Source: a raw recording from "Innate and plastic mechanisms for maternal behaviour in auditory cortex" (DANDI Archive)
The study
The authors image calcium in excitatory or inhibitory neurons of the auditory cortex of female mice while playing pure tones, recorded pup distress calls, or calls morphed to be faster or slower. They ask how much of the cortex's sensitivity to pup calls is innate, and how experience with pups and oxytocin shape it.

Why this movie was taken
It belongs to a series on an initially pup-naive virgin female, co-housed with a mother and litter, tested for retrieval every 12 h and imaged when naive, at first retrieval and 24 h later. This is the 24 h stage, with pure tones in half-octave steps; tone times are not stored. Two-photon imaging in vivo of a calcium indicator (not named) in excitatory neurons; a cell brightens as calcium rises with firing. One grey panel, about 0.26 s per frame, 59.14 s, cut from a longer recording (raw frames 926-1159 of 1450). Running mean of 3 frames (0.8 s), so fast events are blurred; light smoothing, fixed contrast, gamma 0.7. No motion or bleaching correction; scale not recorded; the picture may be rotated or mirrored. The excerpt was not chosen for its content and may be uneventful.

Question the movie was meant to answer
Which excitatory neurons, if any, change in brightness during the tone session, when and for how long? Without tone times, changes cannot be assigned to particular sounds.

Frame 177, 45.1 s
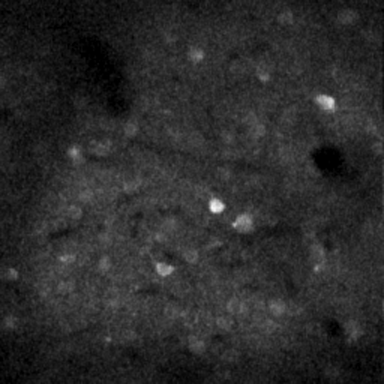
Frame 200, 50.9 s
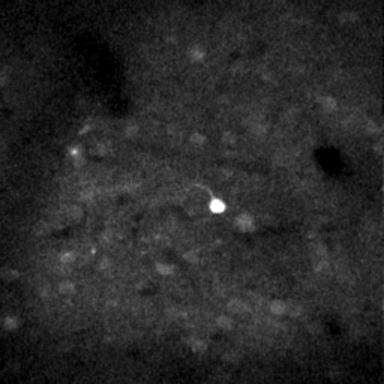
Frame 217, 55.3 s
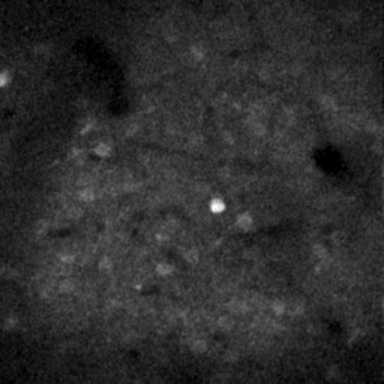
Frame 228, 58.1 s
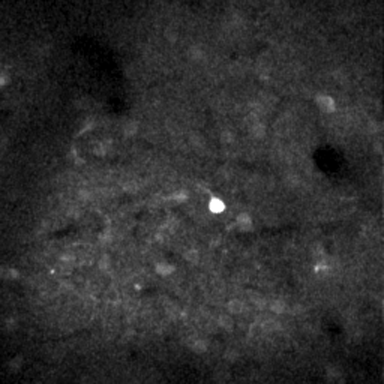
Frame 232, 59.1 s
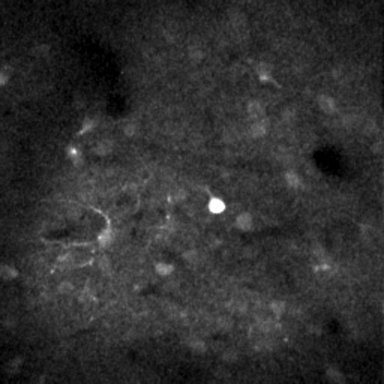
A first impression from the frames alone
The last event fills the dendritic tree more than the soma, unlike the same neuron's earlier long activation. Seen: at 59.1 s the curved dendrite, a second process and finer branches are about as bright as the soma or brighter. From 10 to 21 s the soma was raised for a long time with mainly the curved branch visible. Known: dendritic calcium spikes and high-frequency bursts can load branches more than single spikes do. Inference: this may be a dendrite-weighted event, possibly under arousal or strong shared input, because other structures brighten too. Branches also rise faster than the soma, and the excerpt ends before the soma may have peaked.

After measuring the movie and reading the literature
Neuron's branches and body light together, as before
In the last second of the clip one auditory-cortex neuron brightens in its cell body and branches together; measured fairly, the branches do not outshine the body, and their share is much like that at the start of the same cell's earlier long activation.

A neuron in auditory cortex, quiet for the preceding seconds, becomes active in the last 1.3 s of the clip. Its cell body, a curved dendrite and two further processes brighten together. The first reader took this as an event that fills the branches more than the body, unlike the cell's earlier long activation.

The event is real; the contrast drawn from it does not hold. In linearised intensity no free branch reaches the soma (0 of 3; 1727, 1200 and 1728 against 2015). Gamma and gain make them look level. The earlier activation lit the same branches, not only the curved one.

The comparison was also between different phases. In the earlier activation the branch-to-soma ratio was 0.52-0.56 early and 0.29 on the late plateau. The final event, cut off while still rising, gives 0.69-0.81. Raw ratios of this cell's other onsets run from 0.43 to a noisy 0.98, and masks disagree on whether the final event ranks first.

The decisive test asks whether branches exceed what the soma predicts when allowed their own decay. I first found an excess in the final event, but the earlier event had been in the training set. Holding each out in turn, the final event exceeds the prediction 1.44-2.48-fold, and the earlier one 1.46-2.66-fold, across the same four masks. Both of the two large events therefore behave alike. Against my reading, the final event's residual is larger in noise units (4.4-6.4 against 3.3-4.8), its raw ratio is higher than the earlier onset's, and a smaller event at frame 181 has a lower ratio although it too is an onset.

The shared excess may reflect faster spiking, dendritic supralinearity or a nonlinear indicator. None was tested: the indicator is unknown and frames of 0.26 s are averaged in threes. The branch leads are less than a frame and not unique to this event.

Sizeable movement is unlikely. Local correlation stays at 0.873, where a 2 px shift, a 2 px blur or 10% foreign structure lowers it to 0.82-0.83; changes of about 1 px could not have been seen. Much of the field brightens at the same time (2.3% of pixels against 1.0% before), cause unknown.

Ratios vary in four of six other cells measured, three of them affected by clipping. The nearest work opened, Kerlin 2019, already describes mostly global dendritic events with different soma and dendrite decay. The record does not mention dendrites and the source paper could not be opened. Nothing here is new.

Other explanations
1. A dendrite-weighted event (dendritic spike or burst) peculiar to the last second, about 8%. FOR: raw ratios above most earlier windows. AGAINST: held-out excess equal to the earlier event; n=1; no electrophysiology; mask-dependent.
2. Supralinear branch loading in both large events, about 35% (compatible with the best explanation). FOR: 2 of 2 large events exceed a linear model in 4 of 4 masks. AGAINST: of the smaller windows, the frame-181 event fits on the curve and auto mask (1.03, 1.07) but exceeds on left and lower (1.52, 1.87); others are too noisy; model trained on smoothed data; indicator unknown.
3. Movement, about 5%. FOR: no motion correction. AGAINST: measured lateral shift within 0.2 px from frame 227; local correlation 0.873 in the event and 0.872 before; positive controls fall to 0.833 (2 px shift), 0.831 (2 px blur) and 0.819 (10% foreign structure). A 1 px shift or blur gives 0.861-0.862 and could not be told from frame noise (sd 0.018), so a very small axial shift is not excluded.
4. Diffuse neuropil and neighbouring processes, about 15% as a minor contributor. FOR: local median rises from about 1390-1420 to 1690-1717, highest in the clip; active pixels reach 2.3% against 1.0% before. AGAINST: local background subtracted; same branches in earlier maps.
5. Arousal or shared input: field-wide brightening is seen, its cause untested. Peaks of 1.3-2.1% recur in NV37-966.
6. Gamma 0.7 and gain: makes branches look as bright as the soma.

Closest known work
Nearest: PMC6821494 (Kerlin 2019, opened, passages). L2/3 and L5 neurons of motor cortex: most dendritic transients coincide with global events, soma and dendrite decays differ and are fitted with a kernel, and local amplitude may be modulated during global events. Differs: area, task, speed, many cells. Left as new here: nothing beyond one example in auditory cortex.
PMC6974354 (Francioni 2019, opened, passages): V1 layer 5, soma-trunk r 0.74, rise and decay slower in the soma; coupled events attributed to high-frequency bursts or strong tuft drive. Differs: apical, deep, ex vivo calibration.
PMC9233502 (opened, passages): L2/3 auditory cortex tuft and basal dendrites, anaesthetised, learning; not event-by-event ratios.
PMC5504123 (opened, passages): basal dendritic calcium boosted by high-frequency spikes in L5B but not L5A, in slices.
PMC13475495 (abstract only): dendritic calcium spikes in CA3.

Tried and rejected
My first reading, that a modest branch excess was left over in the final event alone (curve 1838 against 1176 predicted, residual 660 against a training maximum of 333), was rejected: the comparison was unfair, since the earlier event had been in the training set. Held out, it shows the same excess.
Saturation: excluded for the target (max 7638 of 9862), not for N1 or the NV50 cells. Mask bias: several masks tried, and they disagree on rank; random-site null medians 0.03-0.12. Movement: positive controls run. The bottom process was dropped from the tree. NV37 movies: different field. One script crashed, rerun as a check.
Tests that cannot be run: whether the soma overtakes after frame 232 (the clip ends; soma increments were falling, 545, 492, 359, 199), the native frame rate, and tone, running or pupil records.
Excerpting and averaging: the cut at frame 232 removes the peak and decay, and so favours a branch-rich look; the 3-frame mean blurs the timing of sub-frame leads; gamma raises dim branches.

